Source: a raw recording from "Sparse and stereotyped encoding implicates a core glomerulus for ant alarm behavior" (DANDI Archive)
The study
The authors image the antennal lobe, the first smell centre of the brain, in living clonal raider ants (Ooceraea biroi) given alarm pheromones, general odorants or paraffin oil (control). They ask how alarm pheromones are represented across glomeruli, and how alike this is between individuals.

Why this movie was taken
It is one of many recordings across ants, odours and concentrations, from the unilateral alarm pheromone set; it was not picked for what it shows. A transgenic worker (98-104 days adult) expresses GCaMP6s in olfactory sensory neurons, whose axons end in the glomeruli; brighter means more calcium. The alarm pheromone 4-methyl-3-heptanol (0.75%) is given from 2.3 to 7.3 s. Right antennal lobe; up is lateral, right anterior, though the picture may be rotated or mirrored. Left: fluorescence, dim planes brightened. Right: largest dF/F among planes against the first two volumes, black 0% or less, white +150%; falls are not shown, and movement or depth drift can cause speckle, patches or bright edges. Maximum projection of 8 planes, 15 µm apart (35-140 µm deep), shifted to cancel sideways movement only. 40 volumes, about 1.2 s apart, 0-47.18 s; 0.385 µm per pixel.

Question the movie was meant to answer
Does calcium in the olfactory axons change around the odour pulse, and if so where, when and for how long?

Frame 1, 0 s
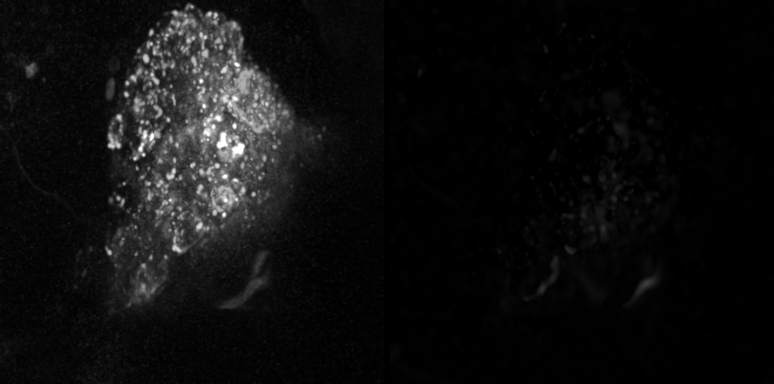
The olfactory sensory neurons are at rest, with 2.3 s to go before the pheromone arrives. Their cell bodies lie in the antenna; their axons enter the antennal lobe and end in glomeruli, where, in insects generally, axons carrying the same receptor converge and excite projection neurons and local interneurons. An odorant opens receptor channels in the antenna, spikes travel down the axons, and calcium enters the terminals, driving transmitter release. GCaMP6s reports that presynaptic calcium, so this is the lobe's input rather than its output. The clonal raider ant has about 500 glomeruli, and the experiment asks which of them 4-methyl-3-heptanol, one of its own alarm pheromones, recruits.

Resting GCaMP6s already outlines the lobe as a dense mass of axon terminals, with rounded, rimmed glomeruli visible in places. The many bright spots are probably swollen terminals or clumped indicator; brightness here mixes indicator amount with resting calcium, so it does not mark active glomeruli.

The dF/F map is nearly black, as it must be when this volume is part of its own baseline. Its faint patches, and the curved streaks beside the lobe that match a fibre- or trachea-like structure, probably reflect slight movement between the two baseline volumes, not odour-evoked calcium.

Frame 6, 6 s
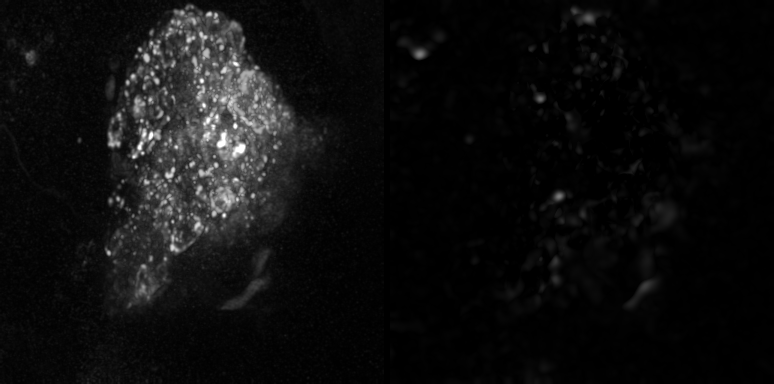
Nearly 4 s into the pheromone pulse, the sensory axons show no strong, glomerulus-sized calcium rise. The resting pattern of GCaMP6s in the terminals looks much as before, and only about 1% of the lobe exceeds +20%, so most of its input is not visibly recruited.

The best candidate is one compact spot in the medial half of the lobe, about 3-4 µm across and so far smaller than the rimmed glomeruli. It is absent at 1 s, appears in the volume that begins at odour onset, peaks near +70% at 4 s and has sagged only a little by 6 s, while a neighbouring spot and most other patches flicker. Sustained calcium entry in a few terminals would look like this. Its prompt start does not count against it: in two other workers given the same dose, pulse-timed sites also rise in this first volume. One small spot is still thin evidence.

Movement is a real alternative: tissue outside the lobe brightens from about 5 s, the fibre-like structure keeps changing, and the brightest terminal cluster has altered shape. The tissue has probably shifted in depth. A true odour response should decline after the pulse ends at 7.3 s, though movement could also reverse.

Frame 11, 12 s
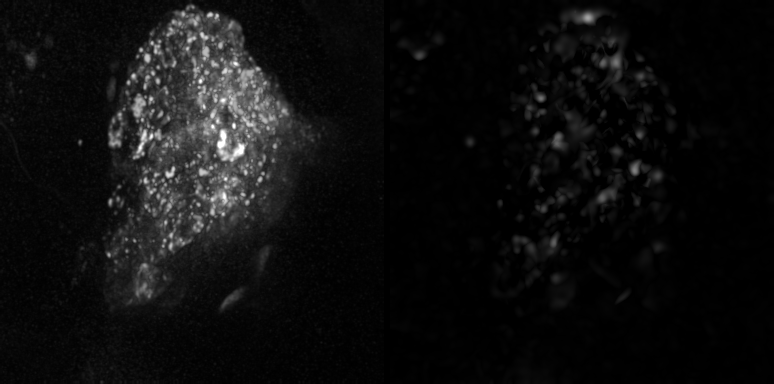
The lobe is probably being moved by the living ant, not switched on as a whole by the pheromone. Scattered patches strengthen at 10 s, nearly vanish at 11 s and return more widely at 12 s, almost 5 s after the pulse ended. Many of them reappear in the same places, and in step with them the brightest terminal cluster alternates between separate spots and a ring, while the fibre-like structure outside the lobe also changes shape. GCaMP6s decays slowly, so a lobe-wide calcium signal is unlikely to disappear and return within about a second each way. Back-and-forth movement in depth, perhaps from gut, muscle or haemolymph pumping, fits better than steady drift.

The medial candidate spot does not join this alternation. It holds above +50% at 7 s, weakens to about +35% at 8 s, lingers near +30% at 10 and 11 s, and is down to about +20% at 12 s, when its surroundings are brightest. That gradual decline after odour offset suits falling presynaptic calcium better than back-and-forth movement, although a bright terminal drifting slowly out of the imaged planes could also produce it. An elongated patch beside it flashes at 7 s and again at 12 s, so it is not tied to the odour. No whole-glomerulus response has emerged.

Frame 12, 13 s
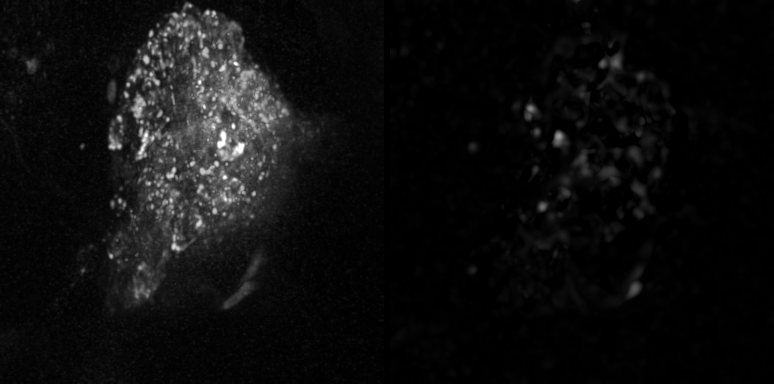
The lobe is still being moved, and nearly 6 s after the pulse ended its sensory axons show no sign of a delayed pheromone response. Within one volume, the elongated patch in the medial half and the bright area at the lateral tip fade, while other patches appear or strengthen elsewhere. Outside the lobe, the fibre-like structure goes from two separate pieces to one longer strip, and the brightest terminal cluster again breaks into separate spots. Tissue sliding through the imaged planes explains all of these together; presynaptic calcium would not redraw a structure outside the lobe.

Two compact patches in the posterior half are now among the brightest. Neither is new: both flickered weakly at 5, 7 and 10 s, were nearly absent at 6 and 8 s, and strengthened at 12 s and again now. Either could be a few terminals with raised calcium, but that on-off history follows the movement rather than the pulse, so depth shift is likelier than a delayed response to 4-methyl-3-heptanol. The medial spot seen during the pulse has nearly gone.

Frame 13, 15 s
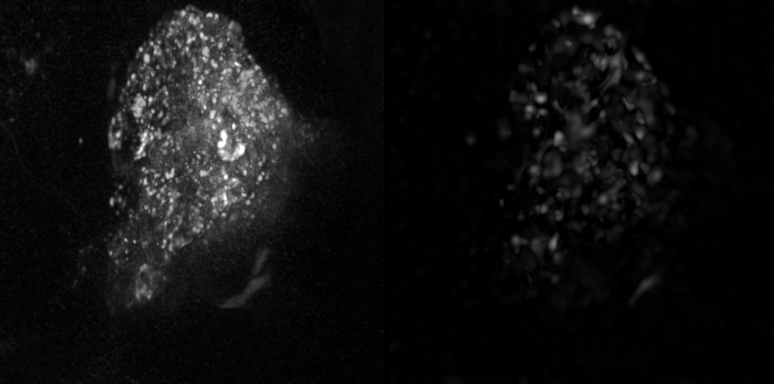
The tissue has probably shifted in depth again, since most of what changes nearly 8 s after the pulse ended is spread across the whole lobe. Within about one volume, weak dF/F patches go from scattered to almost everywhere, from the lateral tip to the medial half. Meanwhile the brightest terminal cluster closes from separate spots into a hook, and the fibre-like structure outside the lobe is redrawn once more. The resting GCaMP6s pattern does not brighten overall, as it should if the sensory axons were firing together.

Many patches are thin, curved or branching, as expected where the edges of terminals and glomeruli slide past their baseline positions. One broader, rounded patch in the posterior half is about the size of a glomerulus, but it is faint and appears with all the others, so it is weak evidence for calcium entry.

The compact posterior patch stays in place, slightly dimmer. Its persistence leaves local, perhaps spontaneous, presynaptic calcium possible, but nothing links it to 4-methyl-3-heptanol.

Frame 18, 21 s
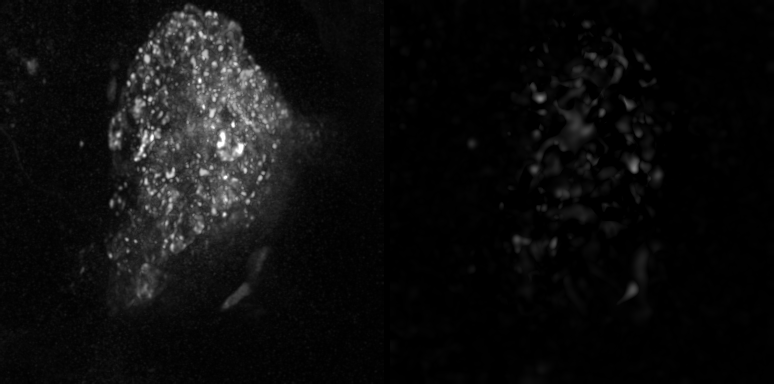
The lobe probably sat in one displaced position for about 4 s and then shifted again, with still no sign of the pheromone recruiting its sensory axons. From 15 to 19 s most weak dF/F patches keep their places. By 21 s, within one volume, the bright lateral tip goes dark and about half of the patches fade, although the brightest terminal cluster stays a hook and the fibre-like structure outside changes little, so this shift is probably modest or uneven across the lobe. Slow GCaMP6s decay would not be expected to clear so many sites at once. This hold-then-shift pattern makes regular pumping less likely than I suggested at 12 s, and irregular muscle or posture changes more likely, although 1.2 s sampling could hide a faster rhythm.

The compact patch just posterior to the centre, bright since 13 s, dips at 16 s, recovers to about +75% by 19 s and then vanishes with this shift, so it is weak evidence for calcium entry. A broad central patch and a small anterior spot survive it. Sustained presynaptic calcium could do that, but so could lasting displacement, and neither follows the pulse, which ended about 13 s ago.

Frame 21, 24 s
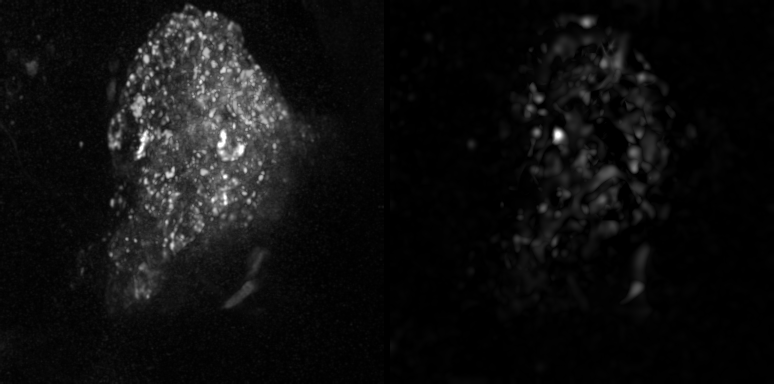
The strongest local signal so far now sits in a small part of the lobe just posterior to its centre, the compact patch that was bright until 19 s and vanished at 21 s. It reappears within one volume at 22 s, holds its place and is strongest at 24 s, at about +140%. Nearly half of the surrounding patches weaken at 22 s, then patches return and spread widely. Local, perhaps spontaneous, calcium entry into a few terminals or one small glomerulus would fit that strength and persistence.

Movement remains a serious alternative. The spot returns just as the lateral tip brightens again, and it strengthens as the brightest terminal cluster fills out into a thicker hook. It has gone dark and come back with the surrounding tissue before, so the tissue may have brought a bright terminal back into the imaged planes. The broad central patch fades at 22 s and only partly recovers, which weakens the case for sustained calcium there.

About 17 s after the pulse ended, none of this looks like a response to 4-methyl-3-heptanol.

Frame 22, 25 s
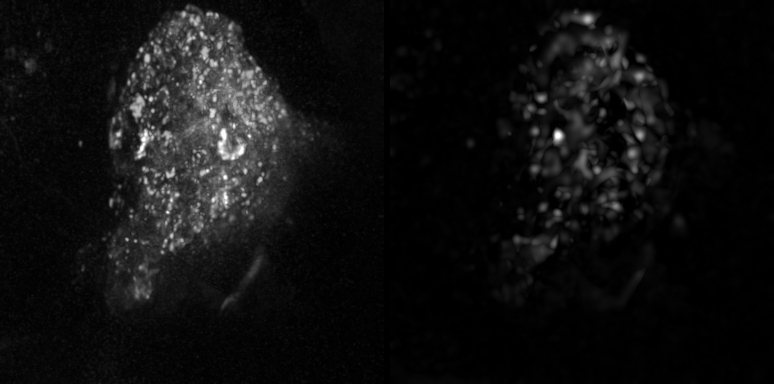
The lobe has probably shifted slightly again, and about 18 s after the pheromone ended its sensory axons still show no odour-linked response. Weak dF/F patches strengthen and spread within one volume, mainly in the central, medial and lateral parts. Many are curved or branching, as expected where terminal edges slide past their baseline positions, and resting GCaMP6s does not brighten to match.

The small site posterior to the centre stays at nearly full strength while its surroundings change, so local presynaptic calcium remains possible. It is not an independent test, though: the brightest terminal cluster is still a hook, the shape it had when this site was bright before, so the same bright terminal may simply still be in the imaged planes.

The fibre-like structure outside narrows into one continuous strip and loses most of its dF/F while that hook barely changes. The tissue therefore probably deforms rather than moving as one block, making the fibre only a rough guide to movement within the lobe.

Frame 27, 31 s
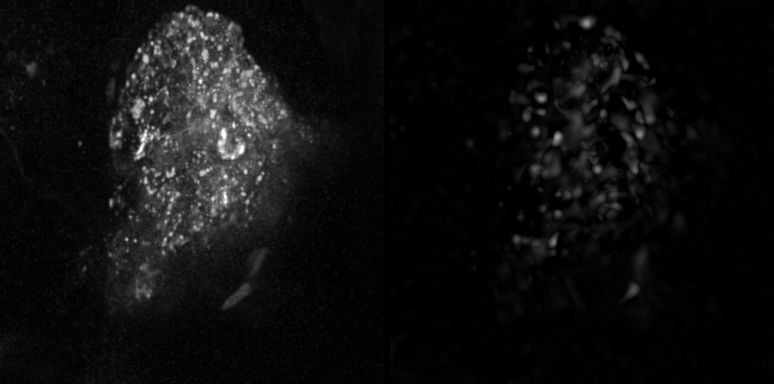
The lobe probably held a similar position until 30 s and then shifted slightly. By 31 s, almost 24 s after the pheromone ended, its sensory axons still show no odour-linked response. The small site posterior to the centre stays bright for about 5 s, then loses much of its dF/F within one volume. Slow GCaMP6s decay in one site could look like this, but the lateral tip and many scattered patches fade with it, which favours movement over the end of local presynaptic calcium.

The brightest terminal cluster remains a hook throughout, so its shape misses this shift and was a weaker guide to depth than I assumed at 24-25 s.

From 27 to 31 s the lateral tip and the fibre-like structure outside seesaw: the tip is brighter at 28 and 30 s, when the fibre is faint, and dimmer at 27, 29 and 31 s, when it is fuller. This revives rhythmic pumping, which I downgraded at 21 s, perhaps superimposed on irregular shifts; its true rate could be faster than this sampling shows.

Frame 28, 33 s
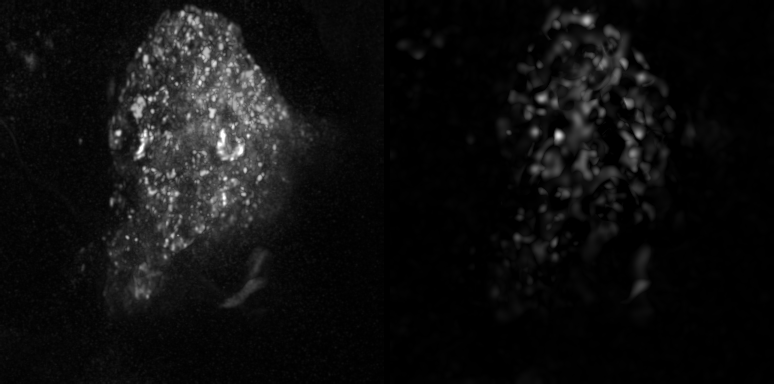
The lobe has probably been displaced again, this time clearly enough to change its outline, and almost 26 s after the pheromone ended its sensory axons still show no odour-linked response. In resting GCaMP6s, the posterior-lateral border loses terminals and straightens, while faint dF/F patches appear in tissue beyond it and the fibre-like structure is redrawn. Presynaptic calcium in the lobe would not explain these changes; a depth shift or deformation would.

The small site posterior to the centre brightens again, so its fall at 31 s was not the lasting end of a calcium event. Renewed calcium entry could do this, but the lateral tip and many scattered patches strengthen with it, as they did before, which favours one terminal being carried in and out of the imaged planes.

The rounded patch just medial to that site and the broad central patch keep their places. Sustained calcium there remains possible, but lasting displacement would look the same.

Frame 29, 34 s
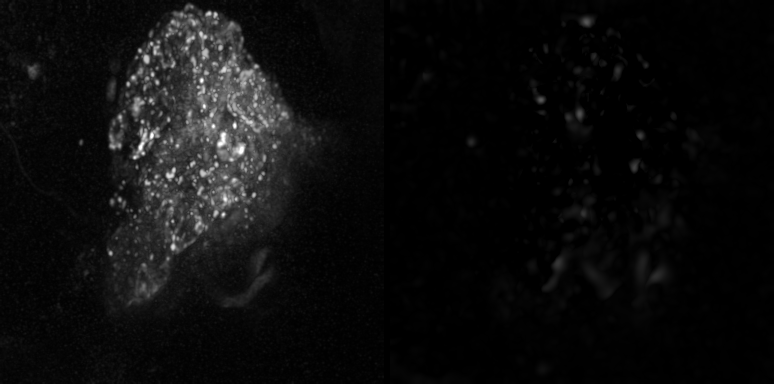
The lobe has probably moved back close to its baseline position. Within one volume, dF/F collapses almost everywhere, while resting GCaMP6s shows rounded, rimmed glomeruli again along the posterior border, in the anterior-lateral part and medially. The sensory axons stay bright overall, so a lobe-wide loss of presynaptic calcium is unlikely, and slow GCaMP6s decay would hardly clear so many sites together. The return is probably incomplete: faint streaks remain near the medial end and around the fibre-like structure. Sites now below baseline would also look black.

The small site posterior to the centre and the rounded patch medial to it vanish with the rest, and the broad central patch is all but lost, which weakens the sustained calcium I left open at 33 s. The exception is a compact spot beside the broad patch, on its lateral side, which stays near +37%; a few others, mostly anterior or posterior-lateral, survive more dimly than before. Lasting local calcium could explain the spot that holds its level, as could residual displacement. Nearly 27 s after the pulse, none looks like a response to 4-methyl-3-heptanol.

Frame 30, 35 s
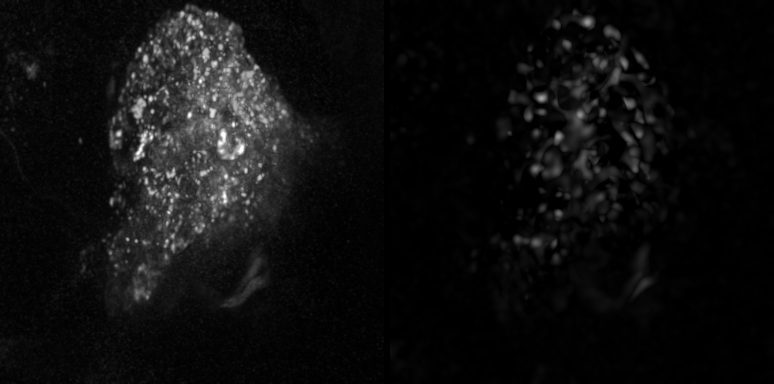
The lobe has probably been pushed away from its baseline position again, so the near-return at 34 s was brief, and almost 28 s after the pheromone ended its sensory axons still show no odour-linked response. Within one volume, dF/F returns across most of the lobe, much of it as curved edges around dark rounded areas, as expected where glomerular borders are displaced. In resting GCaMP6s, the rimmed glomeruli along the posterior border and at the medial end become less distinct, the brightest terminal cluster opens back into a hook, and the fibre-like structure outside is redrawn. The broad medial streaks fade as the rest strengthens, which supports uneven deformation.

The small site posterior to the centre and the rounded patch medial to it probably reappear together, favouring repeated displacement over separate calcium events. Two compact spots, one beside the broad central patch and one posterior-lateral, keep their places through both shifts, but each about doubles as the tissue moves. The spot beside the broad patch goes from about +37% to +71%, well above its level before the near-return. Lasting local calcium remains possible there, yet a rise in step with the shift is what a bright terminal moving into the imaged planes would also give.

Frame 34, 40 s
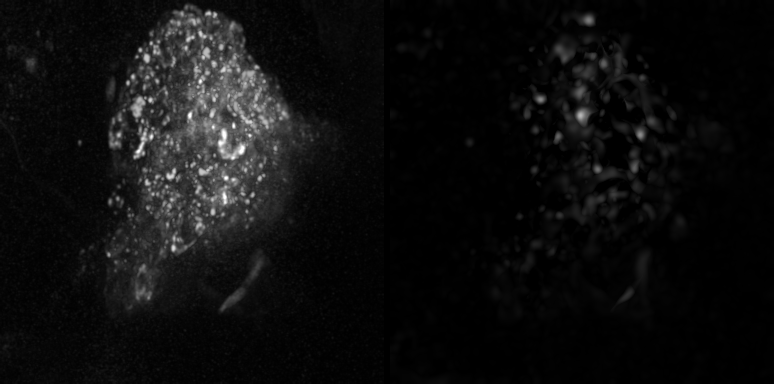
The lobe is probably moving between at least two recurring positions, and about 33 s after the pulse ended its sensory axons still show no response linked to the pheromone. The dF/F pattern strengthens at 36 s, thins at 38 s, returns at 39 s in almost the same form, then thins and rearranges at 40 s. Spontaneous firing across many axons would hardly redraw the same curved edges, whereas tissue returning to one depth would. The small site posterior to the centre and the rounded patch medial to it fade and return with this pattern, again favouring displacement.

The compact spot beside the broad central patch behaves differently. It persists through every shift, then becomes broader and brighter at 40 s, while most patches, including the broad one, weaken. Calcium entry into a few terminals, probably spontaneous, is possible. Yet resting glomeruli at the medial end also look different by then, so a bright terminal moving into the imaged planes remains a serious alternative.

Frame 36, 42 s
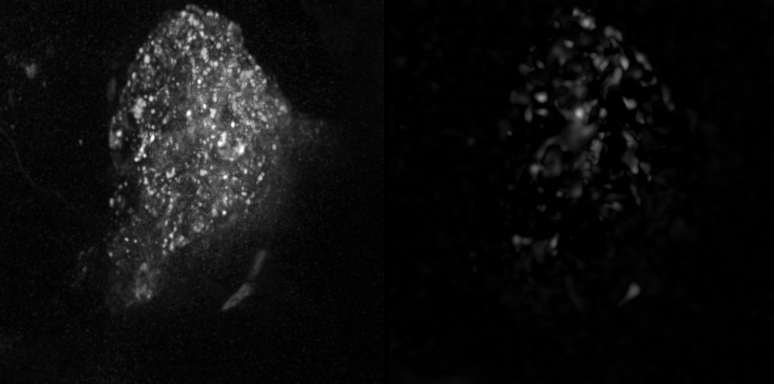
The lobe has probably moved into yet another position, and almost 35 s after the pulse ended its sensory axons still show no odour-linked response. The lateral tip shows broad dF/F at 41 s that breaks into small patches at 42 s, while the faint patches in the medial half mostly fade. In resting GCaMP6s, the brightest terminal cluster keeps its hook at 41 s but loses it by 42 s, when the anterior-medial border also becomes sharper and the fibre-like structure is redrawn. Presynaptic calcium would not change all of these together; tissue displacement would.

The compact spot beside the broad central patch stays in place but becomes narrower, while the broad patch strengthens and gains a curved extension. A calcium event decaying in a few terminals could explain the spot's narrowing. Because its neighbour grows as the tissue shifts, though, displacement is now the likelier explanation for both, which weakens the spontaneous calcium I left open at 40 s.

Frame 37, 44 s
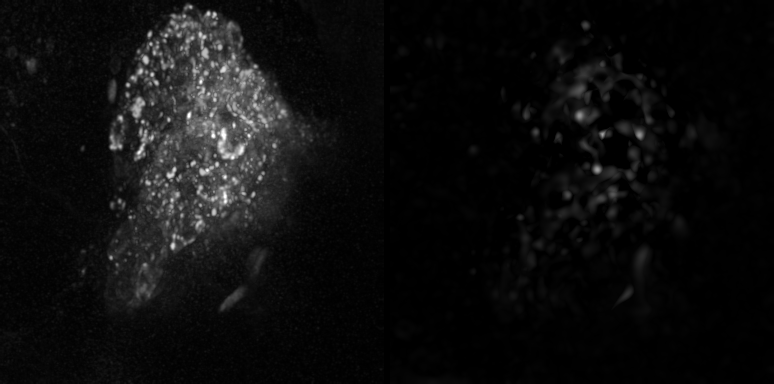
The lobe has probably moved part of the way back toward its baseline position, and about 36 s after the pulse ended its sensory axons still show no odour-linked response. In resting GCaMP6s, rimmed glomeruli stand out again along the posterior border, in the anterior-lateral part and at the medial end, much as at 34 s but less completely, while the fibre-like structure separates into two pieces. In the lateral part most dF/F patches dim or vanish together, leaving faint curved bands around dark rounded areas, as expected from displaced glomerular borders. The medial part does the opposite and gains weak bands, so the lobe is probably tilting or deforming rather than returning as one block. The brightest terminal cluster regains its hook, another sign of displacement.

The compact spot stays in place, only slightly dimmer, while the broad central patch beside it disappears. Their separation weakens my 42 s argument that displacement explains both. Lasting, probably spontaneous, calcium in a few terminals is again possible for the spot, though a bright terminal left out of place could persist too. A new compact spot medial to it appears with the shift, so it is weak evidence for calcium entry.

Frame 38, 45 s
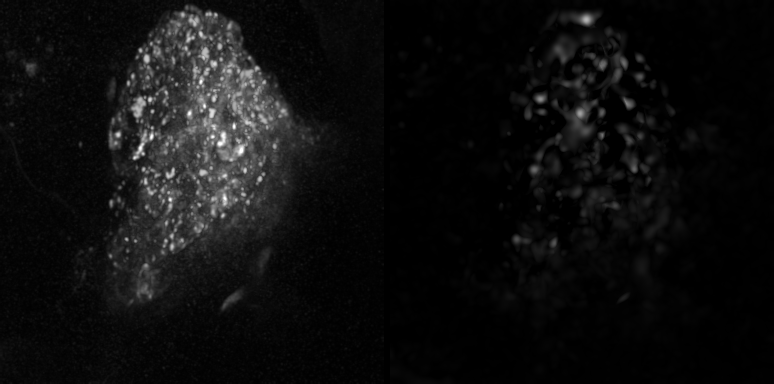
The lobe has probably been pushed away from its baseline position again, so the partial return at 44 s was as brief as the one at 34 s. More than 37 s after the pulse ended, its sensory axons still show no odour-linked response. In resting GCaMP6s, the rimmed glomeruli along the posterior border and at the medial end become less distinct, and the brightest terminal cluster loses its hook. Meanwhile dF/F appears as a bright band along the lateral rim and as thin arcs just inside it, as expected where borders slide past their baseline positions. The fibre-like structure loses most of its dF/F as the lobe gains it, again suggesting uneven deformation.

The compact spot medial to the main one vanishes within one volume, favouring displacement over slowly decaying calcium. The main spot stays in place while the broad central patch returns beside it. Lasting, probably spontaneous, calcium in a few terminals remains possible there, but a persistently displaced bright terminal would look the same.

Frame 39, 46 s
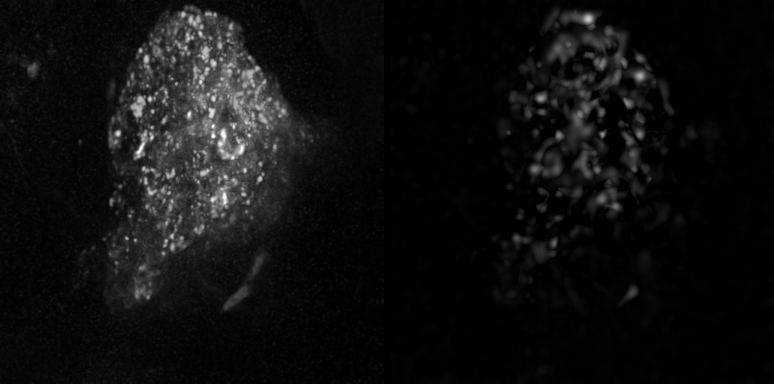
The lobe has probably shifted once more, and nearly 39 s after the pulse its sensory axons still show no odour-linked response. Within one volume, dF/F strengthens through the lateral, central and medial parts, much of it in curved bands. In resting GCaMP6s, the brightest terminal cluster closes from separate spots into a hook and the fibre-like structure joins into one strip. Displacement explains these together better than presynaptic calcium does.

The main compact spot loses about a fifth of its dF/F and merges with brighter surroundings while the broad central patch beside it stays. That small dip neither supports nor excludes the lasting calcium I left open at 45 s. A spot near the anterior-lateral border brightens sharply, but it flashed in the same place at 25, 28-30, 36 and 41 s, each time with a widespread pattern like this one. A bright terminal carried repeatedly into the imaged planes is therefore likelier there than spontaneous calcium.

No convincing glomerular response to 4-methyl-3-heptanol has appeared. A weak or brief one cannot be ruled out, because movement in depth produced most of the visible dF/F.

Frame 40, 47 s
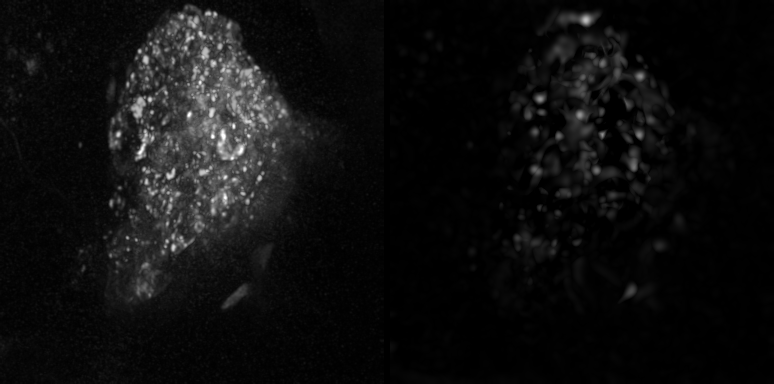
The lobe has probably shifted only slightly, and about 40 s after the pulse ended its sensory axons still show no odour-linked response. About a quarter of the dF/F patches dim and almost none strengthen, in the lateral, central and anterior-medial parts alike, while the fibre-like structure separates into two pieces. The resting GCaMP6s pattern is a little closer to its starting pattern than at 46 s, but less so than at 44 s, so the lobe ends the recording still displaced.

The compact spot beside the broad central patch brightens slightly in the same place, so its dip at 46 s was not the end of a calcium event. Lasting, probably spontaneous, calcium is possible, but a bright terminal held in the imaged planes would look the same. The anterior-lateral spot dims by about a quarter along with its surroundings, which again favours displacement there.

This is the last volume. No convincing glomerular response to 4-methyl-3-heptanol is visible, though movement could hide a weak or brief one.

